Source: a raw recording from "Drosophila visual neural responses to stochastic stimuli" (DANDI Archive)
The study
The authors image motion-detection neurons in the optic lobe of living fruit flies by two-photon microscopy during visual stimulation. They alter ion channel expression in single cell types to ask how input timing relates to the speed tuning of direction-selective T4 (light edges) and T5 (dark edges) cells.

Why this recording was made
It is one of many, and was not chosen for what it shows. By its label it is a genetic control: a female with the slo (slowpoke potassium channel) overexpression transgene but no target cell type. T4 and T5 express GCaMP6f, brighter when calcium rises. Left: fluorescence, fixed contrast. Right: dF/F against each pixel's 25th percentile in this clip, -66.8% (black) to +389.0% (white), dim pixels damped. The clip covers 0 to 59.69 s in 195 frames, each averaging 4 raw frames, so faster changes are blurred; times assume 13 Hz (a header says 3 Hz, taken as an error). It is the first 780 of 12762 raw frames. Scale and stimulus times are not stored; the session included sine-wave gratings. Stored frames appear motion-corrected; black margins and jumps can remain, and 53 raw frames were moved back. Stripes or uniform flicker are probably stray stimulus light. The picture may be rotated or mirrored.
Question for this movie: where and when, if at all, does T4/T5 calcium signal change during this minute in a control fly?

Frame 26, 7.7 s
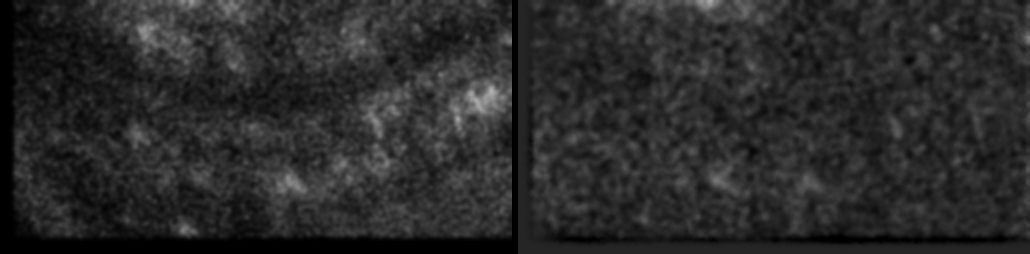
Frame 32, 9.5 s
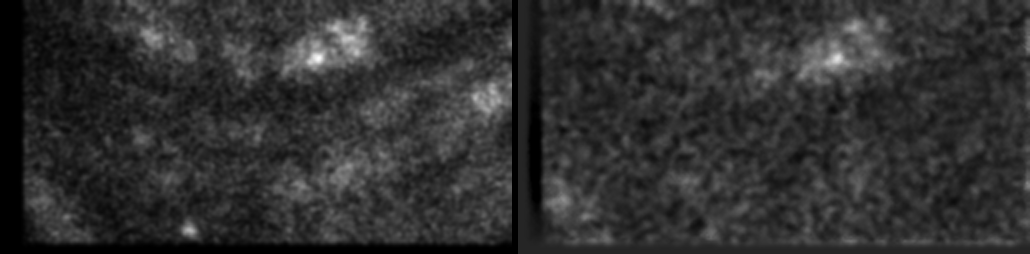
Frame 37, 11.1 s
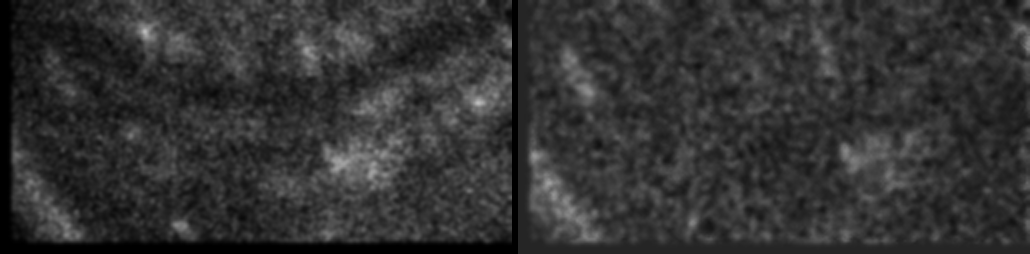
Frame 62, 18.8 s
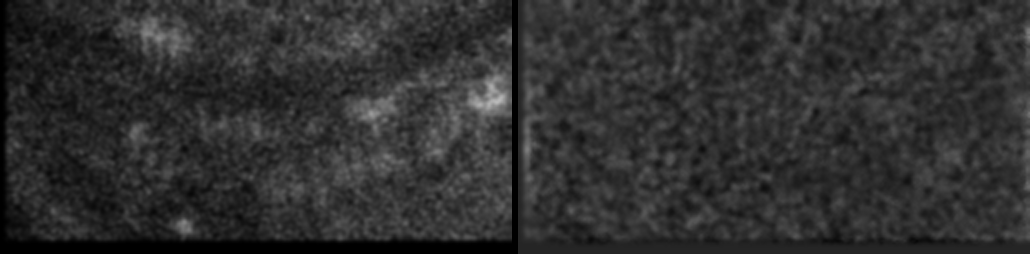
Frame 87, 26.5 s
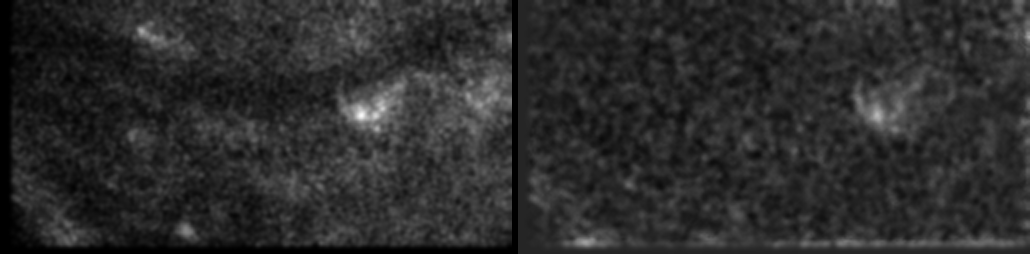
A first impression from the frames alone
A continuous strip responds in the three presumed light-edge bouts but little in the two presumed dark-edge bouts. Seen: the strip brightens in place, in raw fluorescence and dF/F, near 9.5-11.7, 33-35 and 57-59.7 s, and responds little near 24-26 and 46-50 s. It takes part whether the sweep runs away from the band (first and last bouts) or toward it (third). It brightens as a continuous strip and stays up for seconds, whereas the main bands light in discrete patches. Known: T4 prefers light edges and T5 dark edges, and their dendrites lie in different neuropils while their terminals share lobula plate layers. Inference: the strip may be a T4-dominated compartment, such as the proximal medulla dendrite layer. Edge polarity is inferred only from a raised floor that is probably stray screen light.

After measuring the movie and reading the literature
Corner strip responds mainly to light edges
In this fly and four others, a separate strip of motion-detecting nerve fibres at the image edge brightens more when the screen appears to lighten than when it appears to darken (13 of 15 light events beat the same fly's largest dark event), as expected if it holds the input branches of the light-edge (T4) cells.

What could not be tested comes first: no stimulus log or neuropil marker is stored, and each presumed condition occurs once. Light and dark edges are read from a floor that steps up or down.

T4 cells gather input on dendrites in the deepest medulla layer and answer light edges; T5 dendrites lie in the lobula and answer dark edges; both send axons to the lobula plate (known; review opened). With both cell types labelled, one sheet should answer light edges and stand apart from a mixed region that answers both. The corner strip behaves much like that sheet.

After undoing display scaling, registering frames and masking margins, the main strip rose by 198, 257 and 321 raw units in the three floor-up bouts and by 47 and 11 in the two floor-down bouts, against noise of about 8. With background removed the light/dark index is 0.60 for the strip and 0.03 for the bands.

Four of the five other flies show such a strip. Counting events over five flies, 13 of 15 light bouts exceed that fly's largest dark bout by peak, against 9 of 15 in the bands. Both failures are the last light bout; in 82486 it is absent. By mean the count is 12 of 15. The peak index is higher in strip than bands in 5 of 5 flies, but 82486 rests on a tiny strip and its mean index does not separate them. In 83322 the strip also rises slowly near 40 s, outside any presumed edge.

Could processing have made this? Averaging four raw frames blurs timing but cannot create a difference between bouts. Frame shifts and margins were masked, and other flies repeat the result. The dF/F panel was not used. The one-minute excerpt is the real limit: it gives three light and two dark bouts, the last one truncated. ROIs were drawn after seeing the images.

Parts of the first description are weaker. The strip is broad in bout 1 (3.7 s) but 1.8 s in bout 2, near the 1.5 s of band tiles. Sweep directions were not established. The dark response is small, not absent.

Seen: a separate strip with a light preference in the five flies where one is in view. Untested: that it is medulla layer 10, that the signal is in T4 dendrites, and that polarity rather than direction or screen position sets the difference. I put the T4-dendrite reading at about 80%. It is ordinary: medulla ROIs have already been used to isolate T4 dendrites (PMC5737883). The source paper could not be opened.

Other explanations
1. Direction or screen position instead of polarity: about 10%. For: each condition occurs once; two last-bout failures show that the strip does not answer every light bout equally. Against: the first two light bouts exceed the largest dark bout in 10 of 10 cases by peak. Pairing light and dark sweeps by band pattern was inconsistent between flies, so it is not excluded.

2. Another light-preferring compartment, such as T4 axons or a T4-rich part of the lobula plate: about 6%. For: some band patches are light-preferring too. Against: separate sheet; 0-3% of band tiles reach the strip median.

3. Stray screen light: about 2%. Against: floor changes by 30-45 units, main strip by 198-321; the strip decays while the floor stays high.

4. Margin or motion artefact: about 1%. For: 53 raw frames were moved back, some in bout 3. Against: registered and masked; bouts 1 and 5 had small shifts; repeats in other flies.

5. Lobula layer holding T5 dendrites: about 1%; it should prefer dark edges.

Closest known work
Nearest: PMC5737883 (opened). T4 and T5 dendrites were imaged separately by placing ROIs on medulla and lobula and averaging over the neuropil. Same: a medulla ROI taken as a T4-only signal. Differs: upward-tuned subtype only, reverse-phi stimuli, GCaMP6m.

PMC7069908 (opened): review; T4 joins medulla layer 10 to the lobula plate and answers ON edges with little OFF response (citing Maisak 2013). Same effect; differs in using T4- and T5-specific lines.

PMC5582866 (opened): T4 dendrites in the most proximal medulla, T5 in the lobula; same anatomy and polarity, but measures direction selectivity by lobula plate layer.

PMC13211874 (opened): sorts T4/T5 pixels by ON/OFF preference, but within the lobula plate.

PMC8371135 (opened): T4 answers ON, T5 OFF; about T5 inputs.

Left as new: only this dataset's side-by-side view of the strip and the mixed bands, which is a new example and not a new result.

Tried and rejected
- Stray-light floor as the cause: too small and wrong time course.
- Margin shift as the cause: effect remains after registration and masking.
- Prolonged response as a special feature: widths near those of the bands in bout 2; in three other flies bout 1 is 0.9-1.2 s wide.
- Pairing light and dark sweeps by band pattern: inconsistent between flies.
- Orderly travel along the strip: lags of 0-0.6 s in the main movie, too small at 0.31 s per frame.
- Other baselines and mean instead of peak: main-fly result unchanged; event count falls from 13 to 12 of 15 overall.
- The 0.97 index of 83322 is inflated by a negative dark value after a raised baseline; 0.75 with a local baseline.
- rec_15982680: no strip in view. Source paper: unavailable.

